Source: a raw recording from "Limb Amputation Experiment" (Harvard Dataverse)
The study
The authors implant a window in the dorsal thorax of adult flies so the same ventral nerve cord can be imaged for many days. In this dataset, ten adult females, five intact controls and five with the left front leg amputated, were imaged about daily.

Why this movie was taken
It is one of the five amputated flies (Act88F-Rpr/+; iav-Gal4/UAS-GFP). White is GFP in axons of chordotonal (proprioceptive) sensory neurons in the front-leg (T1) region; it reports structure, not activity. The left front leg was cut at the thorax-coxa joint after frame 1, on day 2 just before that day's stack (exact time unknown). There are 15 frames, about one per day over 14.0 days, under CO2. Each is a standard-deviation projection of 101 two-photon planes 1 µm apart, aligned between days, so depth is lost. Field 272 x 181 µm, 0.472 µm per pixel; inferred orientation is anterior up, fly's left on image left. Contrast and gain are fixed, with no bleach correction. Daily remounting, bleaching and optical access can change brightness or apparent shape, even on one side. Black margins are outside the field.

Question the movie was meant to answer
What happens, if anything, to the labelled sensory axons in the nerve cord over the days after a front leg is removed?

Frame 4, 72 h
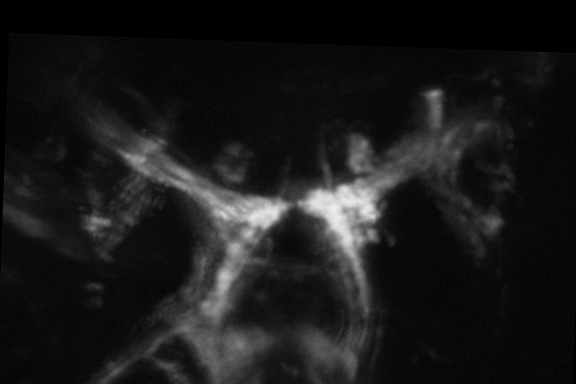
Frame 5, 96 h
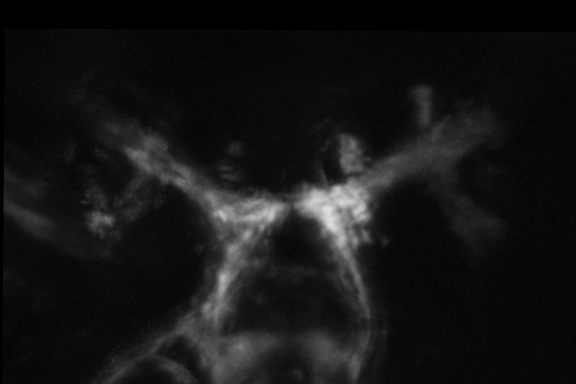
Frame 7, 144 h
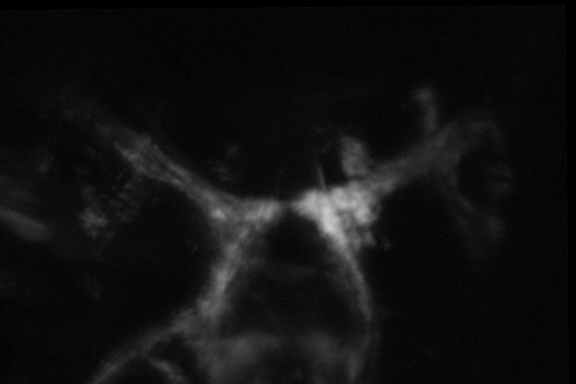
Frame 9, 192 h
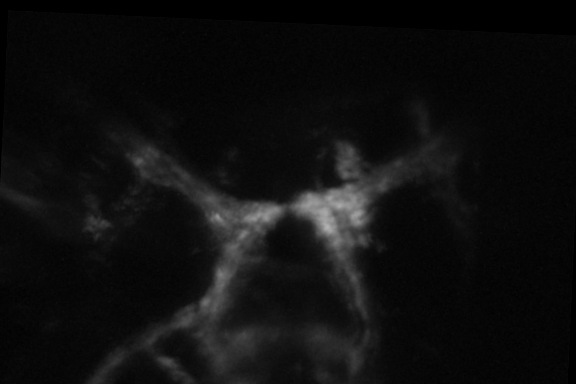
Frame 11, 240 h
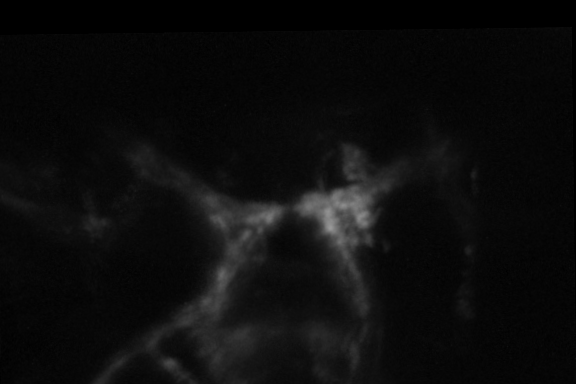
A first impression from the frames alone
A discrete patch of terminals is nearly eliminated while the neighbouring bundle survives. Seen: the left patch falls from parity with the right through 48 h to about a tenth from 144 h and is then undetectable, while a continuous bundle and terminal band remain beside it. The right patch persists, and the earlier notes record the same contrast in other amputated flies. Inference: the patch may be made up almost entirely of axons from the removed leg, with the bundle mixed. The patch would then be a compact readout of leg-axon survival in an iav-Gal4 projection. A difference in glial clearance between neuropil and tract is an alternative.

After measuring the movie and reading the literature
Cut-leg sensory patch fades more than neighbours
After a fly's front leg is cut off, a small patch of sensory nerve endings on that side of its nerve cord loses most of its brightness in all four flies examined, and in three of the four it fades clearly more than the fibre band beside it, which also fades.

What cannot be tested comes first: no axon was traced, depth is lost, and no femur cut or subtype label exists here. Where the patch's axons come from, and why they disappear, is inference.

A leg's sensory axons end in the nerve cord, so removing the leg severs them from their cell bodies. The first reader saw a compact patch on the cut side almost vanish while its neighbours survive.

The patch loss is real: 4 of 4 amputated flies, 0 of 2 controls. In LR_fly4 left and right are equal through 48 h, then the ratio is 0.29 at 72 h and 0.12 at 96 h, ending at 0.05 of its start. The others end at 0.09-0.19, controls at 0.82 and 1.47. Shifting the boxes does not change this. Near-elimination describes two flies; LR3 and LR2 keep an obvious patch.

The contrast with the neighbours is weaker. The band also falls, to 0.32-0.59 of its starting ratio. The patch falls clearly more in 3 of 4 flies; LR2, at 0.52-0.56 patch/band, lies within what Control_fly4 shows (0.54-0.63). Clipping of the left band in frame 1 understates its loss, though in LR4 starting from unclipped frame 2 leaves the contrast intact. The band goes on falling after day 8 in LR3, with weaker trends in LR4 and LR2. Nor is the patch unique: the left lateral tuft also falls, in LR2 further than the patch. The lateral bundle could not be measured.

The likeliest reading is that the patch is mostly leg axons, degenerating as published for another front-leg axon gone by 48 h, beside a band that includes or overlies uncut axons. Slower clearance of the same debris in the band remains open, and the continued decline favours it somewhat. The projection could itself produce much of the contrast, by stacking uncut fibres over the band but not over the patch; it could not produce the one-sided patch loss.

A remnant persists clearly in 2 of 4 flies and keeps a recognisable pattern, best in LR3. LR5's fails the same test. Live axons and immobile debris cannot be told apart.

The source paper, PMC9411199, already plots the loss in two regions of these flies, reports that regions differ and suggests uncut T2/T3 axons. What is left as new is a set of patch-versus-band numbers and their variation between flies, unless its ROIs already include this patch, which I could not see. A useful test is to reopen the depth stacks, then label leg and non-leg chordotonal axons separately.

Overall: a repeatable loss of a reported kind, with its selectivity overstated.

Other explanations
1. Same axons in patch and band, with debris cleared faster from the patch (about 25% as main cause). For: the band keeps declining after day 8 in LR3, with weaker trends in LR4 and LR2, while it rises in both controls; left patch granularity rises in LR4, LR3 and LR2, also expected of sparse survivors. Against: published wing-nerve debris is gradually cleared by 5-10 days, yet the band is still there at two weeks; that was another nerve.
2. Projection (may contribute in any case; about 35% that it makes much of the contrast): the 101-plane standard-deviation projection stacks uncut fibres over the band, while the patch is isolated. Another isolated structure, the tuft, also falls strongly, which fits this as well as mixing. Cannot be tested without depth stacks.
3. Optics, tilt or bleaching on the left (under 5% for the patch loss): control patch ratios move only 0.74-1.77 fold. Control_fly4's own patch/band of 0.54-0.63 shows that optics and clipping alone can give LR2's contrast.
4. Patch outside the sampled depth (under 3%): it would have to happen on the cut side in four flies.

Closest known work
Nearest, opened in passages: PMC9411199 (source paper). Same flies, same loss, ROI heterogeneity and the uncut-axon explanation. Left as new: only the patch-versus-band numbers and the fly-to-fly variation in the remnant, and even these may overlap its ROIs.
PMC5565368 (opened in passages): front-leg cut beside the thorax; Gr22c axons gone by 48 h, clearance needs Draper, fragmentation blocked by Wld-s. Same injury; a single gustatory axon, fixed tissue.
PMC12048489 (opened in passages): EM of front-leg femoral chordotonal axons, some club axons ascending, neck and wing inputs onto shared targets. No injury, and shared targets do not show shared territory with this patch.
PMC10227080 (opened in passages): wing-nerve debris at 2, 5 and 10 days; peripheral nerve.
PMC11724096 (abstract opening only): severed axons begin to degenerate within a day.

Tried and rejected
My first draft's remnant 'in every amputated fly': withdrawn. LR5 fails the template test, and LR4's late excess is at most 1% of f1.
My first draft's 'band roughly flat over days 7-15': wrong; see the Spearman values.
My first draft's 'loss begins only after the cut in each fly': not testable in LR5, and LR3's ratio had already drifted from 2.11 to 1.89 at f2, the stack taken just after the cut.
Lateral bundle ratio: unusable.
Match of the remnant to the pre-cut patch: above the mirrored null in LR3 (0.64-0.85 versus 0.31-0.52), mostly only early in LR2, below null in LR4.
Clipping: 5-22% of the left band and at most 1.1% of the right in amputated f1, no patch pixels; controls 12-25% left, 0% right.
Searches for chordotonal resistance to degeneration and neuropil-versus-tract clearance gave no direct match in the openings returned.

